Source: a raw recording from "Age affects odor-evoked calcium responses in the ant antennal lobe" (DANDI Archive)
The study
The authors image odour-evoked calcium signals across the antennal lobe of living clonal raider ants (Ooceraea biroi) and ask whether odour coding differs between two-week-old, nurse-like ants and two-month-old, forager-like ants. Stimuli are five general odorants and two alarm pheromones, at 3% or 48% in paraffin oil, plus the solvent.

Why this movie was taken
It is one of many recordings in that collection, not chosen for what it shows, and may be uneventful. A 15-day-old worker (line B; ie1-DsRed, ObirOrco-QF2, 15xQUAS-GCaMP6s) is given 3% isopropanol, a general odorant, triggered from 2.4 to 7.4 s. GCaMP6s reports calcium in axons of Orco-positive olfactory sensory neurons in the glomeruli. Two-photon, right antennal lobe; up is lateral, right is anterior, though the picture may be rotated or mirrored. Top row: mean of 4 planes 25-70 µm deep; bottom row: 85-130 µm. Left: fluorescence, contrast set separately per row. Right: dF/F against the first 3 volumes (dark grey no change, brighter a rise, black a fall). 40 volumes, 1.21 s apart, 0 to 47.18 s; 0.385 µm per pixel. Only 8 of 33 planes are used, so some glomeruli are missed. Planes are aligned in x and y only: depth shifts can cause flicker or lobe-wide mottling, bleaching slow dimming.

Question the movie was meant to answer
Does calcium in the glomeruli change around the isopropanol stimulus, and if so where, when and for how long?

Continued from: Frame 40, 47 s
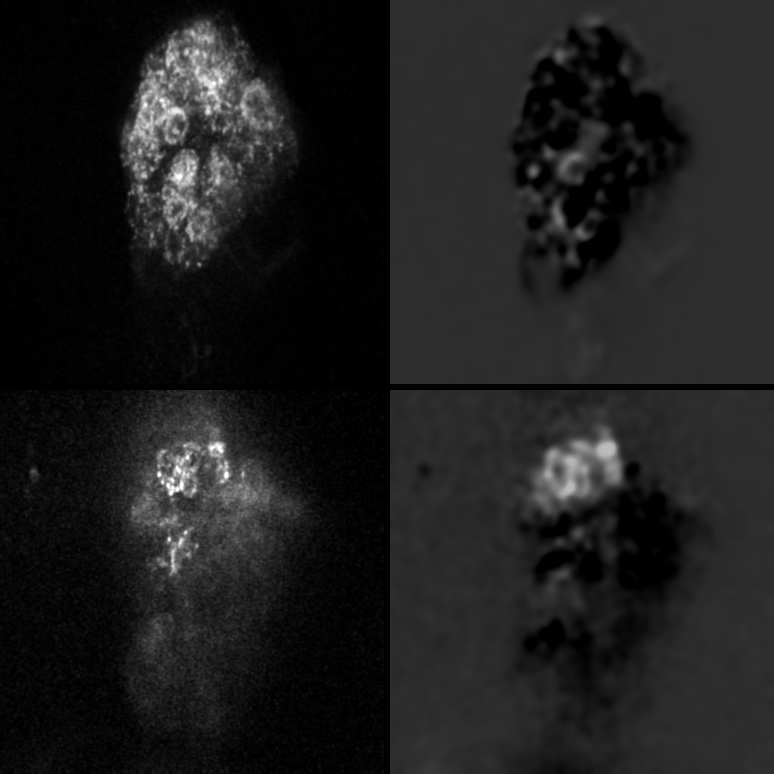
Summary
Orco-positive sensory neurons carry odour information from the antenna into antennal-lobe glomeruli, where spikes should load their terminals with calcium and brighten GCaMP6s. Two neighbouring deep lateral glomeruli dominated this movie. Their terminals were hazy at 0 s, a bright punctate cluster at 2.4 s, and unsteady until 6 s. They brightened at about 7.3 s, peaked near 8.5 s, faded by 13 s, then kept a modest gain to 19 s. Without another odour pulse they rose again at about 20.6 s, dropped at 27 s, rebounded at 27.8 s, weakened from 33 s to a low at 40 s, and stayed bright from 41 to 47 s. These swings followed the shallow glomeruli closely: the pair dimmed whenever the shallow pattern returned towards its state at 0-1 s. The lobe therefore probably moved in depth throughout, with bleaching adding a slow dimming. Deep anterior axons and a medial ring followed a different course: their most sustained gain came at 3.6-6 s, during the odour, then they flickered and slowly darkened.

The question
The movie answers this only partly. The best-timed candidate is a weak gain in deep anterior axons and the medial ring at 3.6-6 s, about 10-25% above baseline and gone by 7.3 s. The same regions brightened over the same seconds in a second isopropanol recording from this ant, so a response is plausible. Its abrupt end, and changing outlines at 6 s, leave motion, or movement triggered by the odour, as alternatives. The lateral pair is weaker evidence. It was bright at 7.3-11 s, but similarly bright at 25 and 31 s and still raised at 41-47 s, and its dark 0 s volume inflates every later gain. At 6-11 s it did exceed what its later dependence on depth predicts, so a small response there is possible. No glomerulus shows a clear, secure isopropanol response, and unsampled planes could hide one; the frames at 4-7, 25 and 40 s show the problem.

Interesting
1. The two lateral glomeruli rise and fall together, sometimes while deep anterior axons do the opposite or reverse alone (44-47 s). Most of this probably reflects their lying at a depth where small shifts matter, though shared bursting or presynaptic modulation could add to it. Confidence in shared activity is low. Record without odour, with a calcium-insensitive marker in the same axons and full 3D alignment; silencing the antenna should abolish true bursts.

2. The lateral terminals form coarse, bright puncta, while several shallow glomeruli have bright rims around dim cores. In honeybees, sensory axons end in the outer cortex of each glomerulus, while projection-neuron dendrites occupy the core and receive local-neuron synapses there (PMC5660842), so the rims may show the same arrangement in this ant. The textures are clear; that reading is a guess. High-resolution fixed stacks with synaptic and projection-neuron labels would test it.

3. The lobe appears to shift repeatedly, which might reflect muscle, gut or haemolymph movement in the head. I am fairly confident of motion but not of its source. Fast imaging of a static marker alongside antennal and mouthpart video would test it, and would show whether the odour itself makes the ant move.

